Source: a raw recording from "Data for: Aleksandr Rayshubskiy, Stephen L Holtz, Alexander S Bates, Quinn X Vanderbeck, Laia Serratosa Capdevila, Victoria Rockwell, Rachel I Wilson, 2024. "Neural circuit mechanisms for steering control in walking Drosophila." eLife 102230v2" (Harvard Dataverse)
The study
The paper concerns neural circuits for steering in walking Drosophila. This deposit holds 177 two-photon trials of the central complex, from four experimental and four control flies. The collection appears meant to compare pump puffs in flies with the ATP-gated channel P2X2 in P-EN1 neurons and in controls lacking the P-EN1 driver; this is inferred from file names.

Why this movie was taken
It is one trial of many, not chosen for its content, and may be uneventful. The living fly is inferred to be tethered on a ball. Top: green, inferred GCaMP6f in E-PG compass neurons (brighter when calcium rises); magenta, red detector, source unknown. Bottom: green dF/F of the same field, black-red-yellow-white for 0 to 2.0, relative to each pixel's 20th percentile. There are 250 frames, 0.2421 s each, covering 0 to 60.5 s. Pulses inferred to be puffs (presumably ATP) fall at 8.7, 34.2 and 60.3 s, the last almost at the end. Each frame averages 3 volumes of 16 planes, so depths overlap. It is smoothed and not motion-corrected, so brain movement can also change dF/F. The neuropil is not named; orientation and scale are unknown; walking is not shown.

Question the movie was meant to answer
Where and when does the green signal change during the trial, and does any change relate to the puff times?

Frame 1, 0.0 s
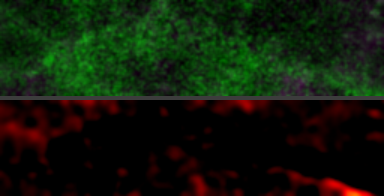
The E-PG neurons are the fly's compass: in other work, each links one wedge of the ellipsoid body to one glomerulus of the protocerebral bridge, and together they hold a local bump of activity that tracks heading. P-EN1 neurons combine that heading signal with turning signals and feed back to E-PGs, pushing the bump around when the fly turns. If this fly carries P2X2 in P-EN1, puffed ATP should open the channel, depolarize those cells and shift the E-PG bump. The file name suggests an experimental fly, so the first test comes at 8.7 s.

For now, before any puff, most E-PG processes sit near their own low calcium level. GCaMP6f is spread through two broad, blurred regions of neuropil, yet these are nearly silent in dF/F, so their brightness probably reflects indicator density and overlapping arbors more than current activity. The strongest rise lies in a narrow band at one lateral margin, with weaker patches toward the opposite side and along the edges. That band could be an active group of E-PG arbors, perhaps part of the bump, but a thin signal along a tissue border could equally come from brain movement. One frame cannot separate these, nor identify the neuropil.

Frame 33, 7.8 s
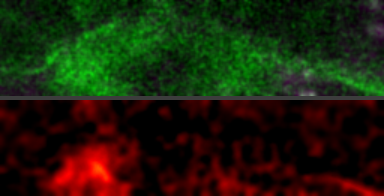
A local group of E-PG arbors becomes active on its own before any ATP arrives. Within one of the two broad neuropil regions, dF/F is low through 2.7 s, weakly raised at 3.9 s, and about 1 at 5.1 s. It sinks by 6.6 s and returns in nearly the same place by 7.8 s, while the opposite region changes far less. GCaMP6f also brightens there in the raw signal, and the patch is broad and lies inside the neuropil, so a real calcium rise is more likely than tissue sliding past.

This could be the compass bump strengthening, weakening and recovering at one heading, or leaving and coming back between samples. In other work, E-PG activity changes with walking and turning, but walking is not shown here. The lateral band now looks more like movement: it dims and returns as a thin edge, and the first frame was blurred throughout. Any puff response must be judged against these spontaneous swings.

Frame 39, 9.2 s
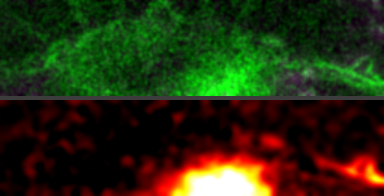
Activity in the E-PG population switches from one region of neuropil to the other just after the puff. The spontaneous patch fades by 8.3 s, recovers by 8.5 s and still holds near 1 at 8.7 s. By 9.0 s it has almost gone, while the previously quiet opposite region has risen steeply, passing the top of the dF/F scale by 9.2 s. GCaMP6f brightens there in the raw signal too, within a largely stable neuropil outline, so calcium entry is likelier than movement.

A delay of about one frame fits a fast ATP-gated channel: P2X2 probably depolarizes P-EN1 cells, which excite E-PGs at a new compass position. In other work, inhibition makes bumps compete, which could silence the old one. A spontaneous jump or pressure effect remains possible with one puff.

Branched fibres at the lateral margin also brighten, so my movement explanation for that band may be incomplete: some could be active neurites.

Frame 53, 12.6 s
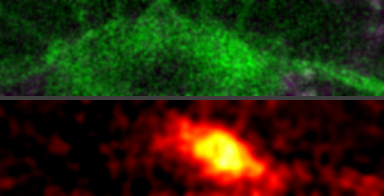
The E-PG bump does not simply fade where the puff left it; it travels through the neuropil. Activity stays at the cropped edge of the field through 9.7 s, then shifts progressively inward from 10.4 to 11.4 s. By 12.1 s it has largely left that edge and weakened, and by 12.6 s dF/F peaks at about 1.7, with a weaker flank reaching toward the apex of the neuropil. GCaMP6f in the raw signal follows the same path while the opposite side stays in place, so neighbouring E-PG arbors are probably being recruited in turn.

GCaMP6f decays within about a second, so a signal lasting over three seconds needs continuing activity. P-EN1 input, released from or still shaped by ATP, could be pushing the bump along, but a turn by the fly would look similar.

My "two regions" may be two sides of one arch around a dark centre, perhaps part of the ellipsoid body ring. The lateral fibre also dims after 11.4 s.

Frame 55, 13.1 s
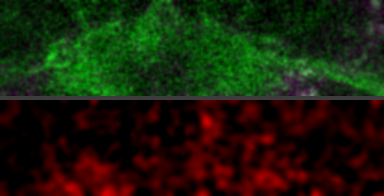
The travelling E-PG bump now collapses almost where it stands. Its peak dF/F falls from about 1.7 to roughly 1.1 by 12.9 s, and by 13.1 s only scattered, low signal remains there, while the raw GCaMP6f loses its bright patch too. A fall this steep is close to the indicator's own decay, so these neurons probably almost stopped firing around 12.6 s. Loss of P-EN1 drive could do this, as could inhibition from a competing bump.

A faint, broad rise to about 0.5 appears low on the opposite side, the side active before the puff, with some raw brightening. It is weak but stands above the near-zero level that flank held while the puff-driven bump was strong. The bump may be re-forming there or sitting mostly beyond the cropped edge. Fine neurites on that side also look sharper, so a slight focus shift may contribute, although the neuropil has not slid sideways. Without walking data, the end of the puff effect cannot be told from a turn.

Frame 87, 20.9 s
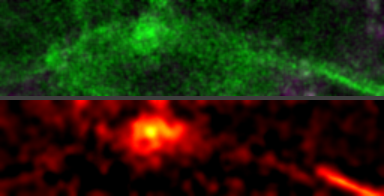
The E-PG bump keeps switching on, fading and moving with no puff in this interval. By 14.3 s it has rebuilt to about 1.5 on the side that responded to the puff, so the 13.1 s collapse was a pause there, not a settled return to the pre-puff side. It is weak at 15.8 s, returns to about 0.9 by 17.0 s with a fainter patch opposite, sinks by 18.0 s, pulses again to about 1.1 at 18.5 s, and fades through 19.7 s. By 20.9 s E-PG arbors near the arch's apex reach about 1.5 and brighten in raw GCaMP6f, while both flanks are quiet.

Repeated pulses at one place suggest a bump whose strength rises and falls at a held heading before it relocates. It has then probably moved to a new heading, through ordinary P-EN1 drive during a turn; the sampling cannot tell travel from a jump. Because such strong changes arise 5–12 s after the puff, large dF/F alone does not identify an ATP effect; timing must.

The lateral fibre brightens too, but it also looks thinner and sharper, so a focus shift may contribute.

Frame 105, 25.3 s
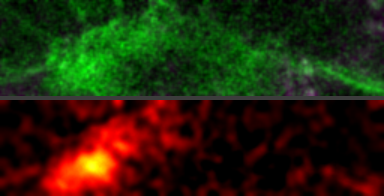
The E-PG bump holds one position for several seconds, then moves quickly along the arch, with no puff since 8.7 s. E-PG arbors near the apex stay active from 20.9 to 24.5 s, fluctuating between about 1.5 and 2.0 in dF/F, while both flanks remain low. At 24.5 s the activity peaks and spreads a shoulder onto the flank away from the bright lateral fibre. By 25.3 s its peak lies well down that flank, at about 1.5, and the apex has dropped to a weak trail. Raw GCaMP6f shifts the same way within a largely stable outline.

The shoulder and trail favour neighbouring E-PGs being recruited in turn over a jump. P-EN1 input during a turn probably pushes the bump while inhibition quiets the arbors behind it, though walking is not shown.

The lateral fibre brightens at 22.4 and 24.5 s, along with the apex, and dims at 25.3 s. It could be neurites of the same E-PGs, but its changing sharpness keeps focus a possible cause.

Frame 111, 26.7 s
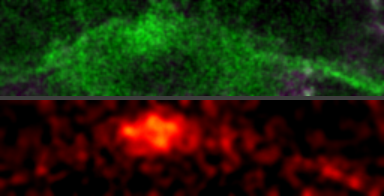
The E-PG bump reverses and returns to the apex, so its move down the flank was a brief excursion, not a new resting position. The flank arbors fall from about 1.5 in dF/F to well under 1 by 25.8 s, when activity is weak and smeared between flank and apex. Its strongest part lies partway up the flank at 26.0 s and near the apex by 26.2 s, with a tail behind. By 26.7 s only a compact apex group remains strong, at about 1.2, and raw GCaMP6f concentrates there too.

The intermediate position favours travel back through neighbouring E-PGs, though fading flank calcium overlapping a rising apex could look similar. A turn and counter-turn, with the left and right P-EN1 populations taking turns to push, is a plausible cause, but walking is not shown. No puff is involved, so reversals within about a second belong to the baseline for 34.2 s.

The lateral fibre strengthens again at 26.7 s, only modestly.

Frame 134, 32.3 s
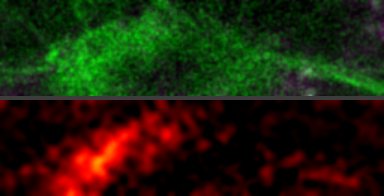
The E-PG bump dims, surges and then swings twice down the flank away from the lateral fibre, still without a puff. E-PG arbors at the apex sink from about 1.1 to 0.7 in dF/F by 28.7 s. By 29.6 s activity reaches about 1.7 between apex and flank, and raw GCaMP6f brightens there. It spreads to the lower flank at 30.1 s, at about 1.3, and is back near the apex at about 1.6 by 30.6 s. It then falls to about 0.6 across the whole span by 31.3 s and recovers to about 1.2 on the lower flank by 32.1–32.3 s, with only a weak trail at the apex.

The elongated stages at 30.1 and 30.4 s favour neighbouring E-PGs being recruited in turn, probably by P-EN1 input during a turn and counter-turn. Bump strength also varies, as it does with turning speed in other work [PMC5440168], though walking is not shown.

The lateral fibre weakens with the bump at 28.7 and 31.3 s. It might be E-PG neurites heading for the gall, but focus shifts remain possible. The 34.2 s puff will probably meet a bump low on this flank.

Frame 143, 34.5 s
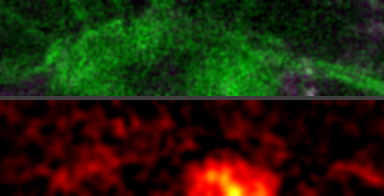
The E-PG bump switches sides for the second time right after a puff. Beforehand it was still drifting as earlier: E-PG arbors low on the flank away from the lateral fibre peaked near 1.4 dF/F at 33.0 s, activity shifted toward the apex by 33.8 s, and it was back on that flank, at about 1.0, at 34.0–34.3 s. By 34.5 s, about 0.3 s after the puff, that flank holds only weak residual calcium. The flank beside the fibre, quiet until then, reaches about 1.6 at the cropped edge, and raw GCaMP6f brightens there within a stable outline.

The apex is quiet at 34.5 s, which favours a jump over travel along the arch, though the bump could pass through the unseen part. In other work, ATP on P2X2-expressing P-EN cells in one bridge glomerulus relocates the bump. Similar drive, plus inhibition of the old bump, probably acts here. Two matching latencies make coincidence unlikely. In three other trials of this fly, all 13 puffs raised the same flank within about 1.2 s, while none of nine puffs did so in one trial of a driverless control fly. That favours P2X2 in P-EN1 cells over a pressure response, though one control trial is a small sample.

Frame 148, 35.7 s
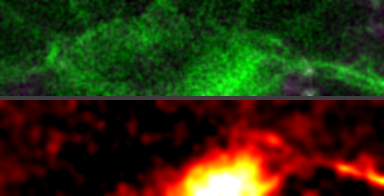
The puff-triggered E-PG bump grows into a strong, sustained state while the old one is extinguished. E-PG arbors on the flank beside the lateral fibre exceed the 2.0 dF/F ceiling by 34.7 s and stay there through 35.7 s, over a far larger area than any spontaneous peak so far, and raw GCaMP6f brightens there too. Residual calcium on the opposite flank is already at background by 34.7 s, half a second after the puff, as expected if those cells stopped firing almost at once.

More than a second of saturation suggests continuing drive, probably from lingering ATP on P2X2-expressing P-EN1 cells, reinforced by the E-PG–P-EN1 loop; GCaMP6f decay adds some persistence. By 35.5–35.7 s the active zone reaches farther inward from the cropped edge, perhaps beginning the travel seen after the first puff, though its peak remains at the edge.

The branched fibre and a thin strand above the bump rise by 35.0 s and stay raised despite changing sharpness, favouring active E-PG neurites over focus alone.

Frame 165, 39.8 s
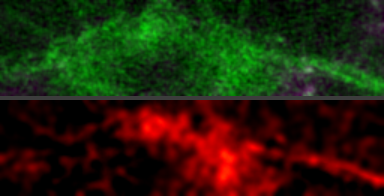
The puff-driven E-PG bump dips, recovers to saturation and then moves inward as it weakens, much as after the first puff. E-PG arbors at the cropped edge fall from above 2.0 dF/F to about 1.6 at 36.2–36.4 s, but exceed 2.0 again at 36.7–36.9 s, now reaching farther up the flank. They decline from 37.2 s, hold between about 1.1 and 1.4 through 38.4 s and drop to about 1 by 38.6–39.1 s. By 39.8 s only weak activity, about 0.8, spans that flank and the apex, where raw GCaMP6f also brightens.

Drive therefore probably lasts about three seconds after the puff. The later decline resembles the first response and probably reflects ATP clearing and P-EN1 drive fading. The bump may then be returning to ordinary heading control, though a turn could also move it.

The dips at 36.2–36.4 and 38.9–39.1 s coincide with a faint rise low on the opposite flank and a changed neuropil outline, without a clear sideways slide, so a brief change of depth may exaggerate them. The similar opposite-side rise at 13.1 s could have the same cause rather than a re-forming bump.

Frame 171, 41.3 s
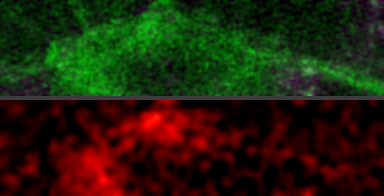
The E-PG bump finishes leaving the puffed side, and activity starts to reappear on the flank that was active before the puff. Apex arbors strengthen to about 1.2 dF/F at 40.1 s, with a tail down the flank beside the fibre that is still broad at 40.3 s. Both fall sharply by 40.6 s. The apex then recovers only to about 0.7–0.8, while that flank goes quiet and the lateral fibre dims with it.

From 40.8 s, E-PG arbors low on the opposite flank rise at the cropped edge and reach about 0.8 by 41.3 s, with raw GCaMP6f brightening there. Since the apex stays active and the arbors between are weak, this is not simple travel along the arch. Two groups may be competing briefly, or activity may be entering from the unseen part. About 7 s after the puff, ordinary heading input has probably regained control.

The neuropil edge there also looks sharper, so movement may contribute, but this steady, broad growth makes my movement-only reading of the earlier opposite-side rises less secure.

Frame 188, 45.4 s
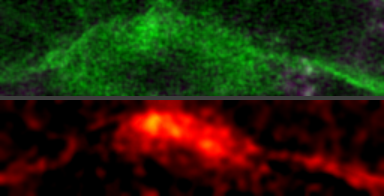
The E-PG bump blinks out, reappears at the apex, then sweeps back and forth along the arch and ends reaching onto the fibre-side flank, 11 s after the last puff. The low group on the opposite flank does not win its contest: it holds about 0.8 dF/F through 42.0 s, the whole arch is nearly quiet at 42.3 s, and by 42.5 s apex arbors reach about 1.1 with only a weak tail on that flank. Activity peaks near 1.5 partway down the opposite flank at 43.7–44.0 s, returns to the apex by 44.7 s, leaving a tail, and by 45.4 s spans the apex and upper fibre-side flank at about 1.2.

The tails favour recruitment of neighbouring E-PGs in the later sweep, probably by alternating left and right P-EN1 drive during turns, though walking is not shown. The blink could be a brief loss of drive, with apex activity resuming as the low group is inhibited. Reaching the fibre side is therefore not itself a puff signature; the abrupt, puff-timed jump to its lower edge is more telling.

The lateral fibre flares at 42.8 s as a thin, sharp line while the bump is modest and the whole neuropil is displaced, so movement best explains that flare. A strand at the other margin rises by 44.7 s, after the tissue shifts the opposite way.

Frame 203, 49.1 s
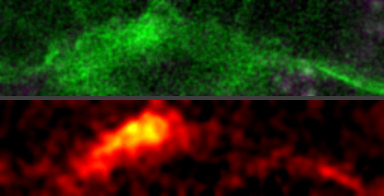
The E-PG bump pauses, rebuilds on the fibre side of the arch, then sweeps across the apex onto the opposite flank, about 15 s after the last puff. E-PG arbors at the apex and upper fibre-side flank drop to a diffuse 0.7 or so in dF/F by 46.7 s. They recover across the same span at 47.4 s, and by 47.6 s the strongest group, about 1.3, lies on the upper fibre-side flank. Activity concentrates at the apex by 48.6 s, and by 49.1 s it reaches about 1.6 and extends well down the opposite flank, where raw GCaMP6f brightens as the fibre-side flank quiets.

This overlapping sequence favours recruitment of neighbouring E-PGs, probably driven by P-EN1 cells on one side during a turn. Recovery over the earlier span suggests that the network, or arbors outside the view, kept the heading through the dip, though brain movement could exaggerate it.

The lateral fibre stays raised at 46.7 s while the bump is weak, and only a short stretch stands out at 49.1 s when the bump is strong, so it is a poor proxy for bump strength.

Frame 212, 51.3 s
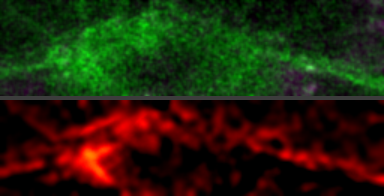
The E-PG bump completes its sweep down the flank away from the lateral fibre, losing strength on the way. E-PG arbors between apex and mid-flank hold about 1.5 in dF/F through 49.6 s. The peak slides to mid-flank at 49.8 s and the lower flank at 50.1 s, near 1.1, while the apex dims. Such a graded shift supports recruitment of neighbouring E-PGs, probably by one-sided P-EN1 drive during a turn. By 50.5 s the whole span sinks to about 0.7, then a compact lower-flank group recovers to about 1.1 by 51.3 s, where raw GCaMP6f also brightens.

That dip and recovery could be the bump weakening and re-forming at its new heading. However, by 51.3 s thin lines rise together along the neuropil's upper border and the neurites at both margins, which points to brain movement or a focus shift, so the final group's shape and strength are less certain than the earlier slide. With the last puff 17 s past, ordinary heading dynamics remain the likelier driver.

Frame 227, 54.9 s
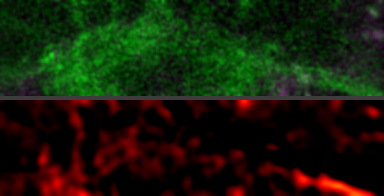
The E-PG bump holds on the flank away from the lateral fibre, then weakens until little of it is visible. E-PG arbors low on that flank stay near 1.2 in dF/F at 52.0 s, activity stretches to the apex at 52.5 s, and it gathers low again by 53.0 s. That may be a brief heading wobble, since both ends are active together. The group halves by 53.7 s, quickly enough to suggest that firing has largely stopped, and a weak recovery along the flank at 54.4 s does not last. Reduced P-EN1 or movement-related drive during slower walking could explain this, but walking is not shown.

By 54.9 s the brain itself has probably moved: neuropil and red-detector spots blur, and the lateral fibre lies lower, reaching about 1.2 while the bump is almost absent. This supports the original movement explanation for the first frame's band. The remaining low-flank signal, near the cropped edge, could be a bump slipping from view or displaced tissue. No puff is involved.

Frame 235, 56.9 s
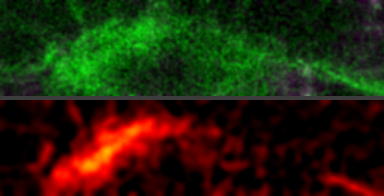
The E-PG bump re-forms on the flank away from the lateral fibre, where it faded. Those arbors stay weak and patchy, below about 0.5 in dF/F, through 55.9 s, and strengthen only modestly by 56.1–56.6 s. By 56.9 s activity reaches about 1.2 in a continuous band from lower flank to apex, and raw GCaMP6f brightens along the same band. The whole span lights up almost together, so this looks more like a weak bump being amplified than one travelling in.

Returning to the same flank suggests that the heading persisted as low-level firing or in arbors outside the view. Renewed movement-related drive, reinforced by the E-PG–P-EN1 loop, could lift it quickly, though walking is not shown and the last puff was over 22 s ago.

The lateral fibre nearly disappears by 55.6 s while the neuropil dims little, supporting movement at 54.9 s. With 3.4 s left before the final puff, the bump again occupies the side from which both earlier puffs displaced it.

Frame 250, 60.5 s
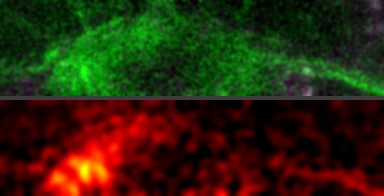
The E-PG bump surges low on the flank away from the lateral fibre, swings toward the apex and returns, all before any visible response to the last puff. Its band flickers to about 1.6 in dF/F at 57.8 s, sinks at 58.1 s, and E-PG arbors near the cropped edge then reach about 1.9 at 58.6–58.8 s, with raw GCaMP6f brightening there too. They stay strong at 59.3 s. By 59.8 s activity spans mid-flank to near the apex, and by 60.3–60.5 s it peaks low again at about 1.5, leaving a weak trail. Alternating P-EN1 drive during turns probably moves it, though walking is not shown.

This unpuffed surge comes close to the display ceiling but stays below it, and the area above 1.5 is less than half that during the puff responses. High peak dF/F alone is therefore a weak puff signature; a large saturated bump after an abrupt switch of sides is stronger evidence.

The 60.3 s puff falls within or just before the last frame, and the fibre-side flank shows only flicker-sized signal. Both earlier switches appeared one frame later, and in other trials of this fly some took close to a second, so the recording ends too soon to call this a failure. The two timed switches point to an ATP effect: 13 puffs in those trials raised the same flank, and nine in one driverless control trial did not.

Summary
E-PG neurons hold a bump of activity that tracks heading. In other work, P-EN1 cells push it around when the fly turns, while inhibition suppresses rival bumps. Here GCaMP6f reports usually one main active E-PG group in an arch of neuropil, probably part of the ellipsoid body. Before the first puff, a group on the flank away from the lateral fibre switched on and off (5.1–8.7 s). From 9.0 s activity jumped to the fibre-side flank, moved inward and collapsed by 13.1 s, then pulsed there from 14.3 to 18.5 s. It reached the apex by 20.9 s and ranged between apex and opposite flank until 34.3 s. After the second puff it jumped again by 34.5 s, exceeded 2.0 dF/F at 34.7–36.9 s apart from a brief dip, and drifted inward while weakening to 39.8 s. The bump then swept the arch (40–53 s), nearly vanished at 54.9 s, re-formed by 56.9 s and surged at 58.6–58.8 s.

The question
Largely answered for two puffs. Green signal changes throughout the trial, mostly as bumps moving, fading and re-forming without puffs, as at 20.9 and 49.1 s. Two changes relate to puff times: activity left one flank and appeared low on the other at 9.0 and 34.5 s, about 0.3 s after the puffs, and saturated one frame later. No other abrupt switch from that flank to this target occurs in the trial. Peak brightness alone is a weak guide, but the unpuffed surge at 58.6–58.8 s stayed below the ceiling and covered less than half the area of the puff responses. In three other trials of this fly, all 13 puffs raised the same flank within about 1.2 s. In one trial of a driverless control fly, none of nine puffs did; its bump kept cycling. This favours ATP on P2X2 in P-EN1 cells over pressure or coincidence. Limits remain: one control trial, no walking record, and many puffs given while the bump lay on the opposite flank, so the starting heading was not random. The third puff is untestable, because the recording ends about 0.2 s later.

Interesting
1. Both puff-triggered bumps appeared at the lower fibre-side edge, then moved inward over seconds. ATP may impose one compass position before ordinary heading input regains control. The shared target recurs across this fly's trials; inward drift is common there but varies in extent. Confidence is high for the timed switch, moderate for P-EN1 as the cause, and low for the cause of the drift. Test it with puffs at random starting headings, walking records, more control flies, and ATP applied to a different P-EN1 group.

2. The bump sometimes faded and re-formed nearby (28.7–29.6, 46.7–47.6 and 53.7–56.9 s). Heading may persist in weak or unseen activity while movement-related drive sets bump strength. Confidence is low to moderate, because the field is cropped and the brain moved near 54.9 s. Test it by imaging the whole ring with motion correction, comparing strength with walking speed and position before and after each pause.

3. The lateral fibre brightened in two settings: when the brain was displaced (0.0–0.5, 42.8 and 54.9 s), and during strong bumps with little displacement (9.5 and 34.7–35.7 s). It could be E-PG neurites, possibly toward the gall, which E-PGs are known to supply [PMC5440168], seen through moving tissue. Confidence is low to moderate. Test it by tracing its anatomy and imaging with a stable, calcium-independent marker.

